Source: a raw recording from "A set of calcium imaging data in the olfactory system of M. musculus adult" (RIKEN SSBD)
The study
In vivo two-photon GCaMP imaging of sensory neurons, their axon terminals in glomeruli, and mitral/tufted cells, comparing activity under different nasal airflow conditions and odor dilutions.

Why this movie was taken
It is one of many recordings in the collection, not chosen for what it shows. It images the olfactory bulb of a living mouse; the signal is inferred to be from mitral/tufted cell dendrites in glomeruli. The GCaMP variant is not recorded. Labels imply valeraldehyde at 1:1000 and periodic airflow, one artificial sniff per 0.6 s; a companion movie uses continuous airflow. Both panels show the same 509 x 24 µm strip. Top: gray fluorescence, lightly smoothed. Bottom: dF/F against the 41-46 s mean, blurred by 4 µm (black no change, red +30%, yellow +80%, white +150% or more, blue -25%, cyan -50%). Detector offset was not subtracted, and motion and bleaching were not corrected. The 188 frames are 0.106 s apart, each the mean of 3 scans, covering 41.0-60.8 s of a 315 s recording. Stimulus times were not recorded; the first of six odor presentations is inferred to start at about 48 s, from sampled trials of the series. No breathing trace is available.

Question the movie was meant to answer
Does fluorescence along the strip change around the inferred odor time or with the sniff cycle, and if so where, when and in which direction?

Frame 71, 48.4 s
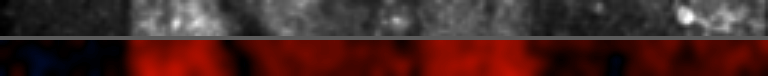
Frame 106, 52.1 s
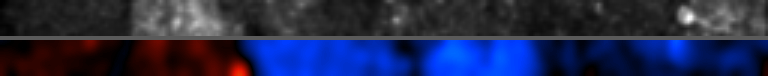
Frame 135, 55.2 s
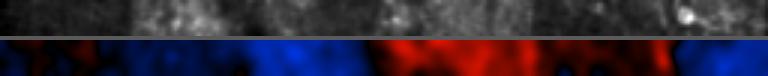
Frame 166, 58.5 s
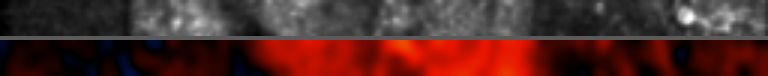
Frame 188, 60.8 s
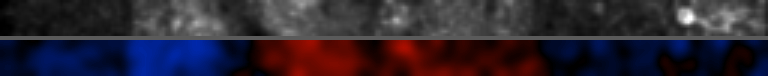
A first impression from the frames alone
One glomerular domain goes through excitation, deep suppression and then many seconds of enlarged sniff responses. The kymograph shows a burst of about 1.1 s with two crests, near +80%. It then falls below the mean within about 0.3-0.4 s, stays at -40 to -44% until about 51.8 s, and from 52.7 s shows sniff peaks that grow to about +59% and fade slowly. The fast fall suggests that input was actively ended. The later phase raises both the mean and the swing, so it is not just slow calcium decay. Candidates are reduced or inhibited sensory release followed by release from inhibition, tuft rebound depolarization, or lingering odor becoming effective again once receptors recover from adaptation. A similar sequence was noted in the continuous-airflow companion, but odor timing is not recorded.

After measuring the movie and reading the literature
After an odor, one glomerulus silences, then overresponds
After a brief burst that was probably an odor, one cluster of nerve endings in the mouse smell center nearly stopped following air puffs for about 1.5 seconds and then followed them about 1.6 times more strongly for several seconds, while a nearby cluster kept following every puff; the cause is untested.

What could not be tested comes first. There is no odor or valve trace, no imaging of sensory terminals, and only one of six presentations in each of two movies. Cause and mechanism are inferred.

What is seen is firm. One glomerular domain follows each artificial sniff with an amplitude of 18%. A two-crested burst reaches +75% and +84%, then the signal drops to about -40% to -44%, and for roughly 1.5 s the sniffs hardly move it (3%). Sniff responses then return larger than before: amplitude 26-29% and mean +23% to +30% in 7 of 7 windows, against 17-18% and about zero in 11 of 11 baseline windows. A nearby region keeps its sniff amplitude and phase throughout, and motion was about a tenth of a micron. Averaging, blurring or excerpting could not make this.

Burst, dip and late excess repeat in the same domain under continuous flow, so in 2 of 2 movies. Enlarged sniff responses can be judged only in the periodic one. Of eight regions, four contiguous ones show the excess, the same four in both movies.

The interpretation is partly supported. This is not slow calcium decay. But the quick fall does not show that input was actively ended: scaled to its floor, it is no faster than the ordinary fall between sniffs and matches the decay in a region without a dip. The dip means that ongoing, flow-driven excitation was lost locally. Reduced sensory drive is the simplest account, since published dual imaging found suppressed mitral/tufted signals nearly always accompanied by reduced glutamate. Inhibition is not excluded; the steady region itself fell 17% during the companion's burst.

In the late phase, the mean above the dip floor and the sniff amplitude grow by the same factor, 1.64 and 1.60, at unchanged phase. The whole drive is scaled up. Residual odor or a gain change would both do this. Faster fading in continuous flow would favor residual odor, but the difference is small (3.3 against 3.9 s, one trial each). Tuft rebound is weakened because two deeply dipping regions show no excess; for it, the excess occurs only where sniff following was most reduced. A valve leak remains possible.

No source text was available, so whether the original paper plots this is unknown. The nearest paper opened, PMC13066794, reports suppression of odor-responsive glomeruli after odor and persistent post-odor activity. What remains as new is the loss and then phase-preserved enlargement of sniff following in one domain. I judge it a clear new example of a known kind.

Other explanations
1) Inhibition within the bulb causes the dip. FOR: B and F also dip, A dips to -0.17 during the companion burst, and a slow bright process at 232-248 px outlasts the burst. AGAINST: the fall is no faster than ordinary decay; A in the main movie and D0 are spared. The needed test (GABA block or terminal imaging) cannot be run. 0.35 for the dip.
2) Post-inhibitory rebound of tufts causes the excess. FOR: the excess occurs in exactly the 4 of 8 regions that lost most of their sniff amplitude (dip amplitude/baseline about 0.6 or less; B about 0.7, F about 0.9). AGAINST: B and F have deep troughs without an excess, and E and the dendrite have an excess after shallow troughs; it lasts over 7 s. 0.15.
3) Gain increase or persistent post-odor activity. FOR: unchanged phase and equal scaling of mean and amplitude. AGAINST: a low residual concentration acting through the same sniff-driven input could scale alike. 0.3.
4) Slow calcium or indicator decay. Excluded as the whole account: the signal goes below baseline and then rises again.
5) Second weak delivery or valve leak. Not excluded, no valve trace. 0.13.
6) Motion, focus, clipping, averaging or display. 0.02.

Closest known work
NEAREST: PMC13066794 (opened), mitral/tufted dendrite imaging in mouse glomeruli. Same: glomeruli that respond to odor are suppressed after offset, others are excited or rebound, and odor information lasts 10-15 s after single 1 s odors. Differs: awake animals, population vectors, no artificial sniffs. Left as new, in the passages I read: one domain that is excited, loses sniff following and then shows enlarged, phase-preserved sniff responses.
PMC8059884 (opened): biphasic glutamate responses (3.5% of pairs), slow returns after offset, suppression tracking reduced glutamate. Differs: no three-phase sequence in passages read.
PMC3578271 (opened): off responses and rebound firing in juxtaglomerular cells inhibited during odor. Differs: other cells, and inhibition came during odor.
PMC6397952 (opened): mitral/tufted responses to concentration decrements; awake spikes.
PMC13116878 (opened): resting glomerular activity depends on airflow.
PMC11908152 and PMC5719977 (opened): no match for offset or rebound terms.
Patterson 2013, PMC3761593: not in the open collection. Matsumoto 2009: reference-list entry only.

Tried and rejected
Drift or focus: small shifts, steady A. Scale clipping: under 0.5% of pixels. Sniff generator pausing: rejected, A keeps amplitude and phase. 'The fast fall shows input was actively ended': not shown, the fall matches ordinary decay.
CORRECTIONS to my first version: (a) I argued that amplitude grew more than the mean (1.6 against 1.28); measured above the dip floor they grow equally (1.60 and 1.64), so that argument is withdrawn. (b) I said the excess halves by about 56 and 60 s; the direct measure is 56.8 and 58.3 s, so the washout argument is weak. (c) I said the excess is unrelated to the dip; it is unrelated to trough depth but does go with loss of sniff following, 4 of 4 regions.
Projection, averaging and excerpting: each frame is the mean of 3 scans and sniffs have about 5.7 frames, which blunts peaks but cannot create an 8-s change confined to part of the strip. The 4 um blur can spread signal at borders: late excess falls from 0.26 to 0.11 across C's edge (524-548 px), then rises to 0.26 in the process, so the process is separate, while the edge at 385-420 px may be partly spread. The excerpt holds 1 of 6 presentations and ends before full recovery. Decay fits for B and the process in the periodic movie were unconstrained and not used. Pixel correlation of dip and excess (-0.51) is no stronger than that of burst and excess (+0.51). A third movie was refused; two searches were over the limit.

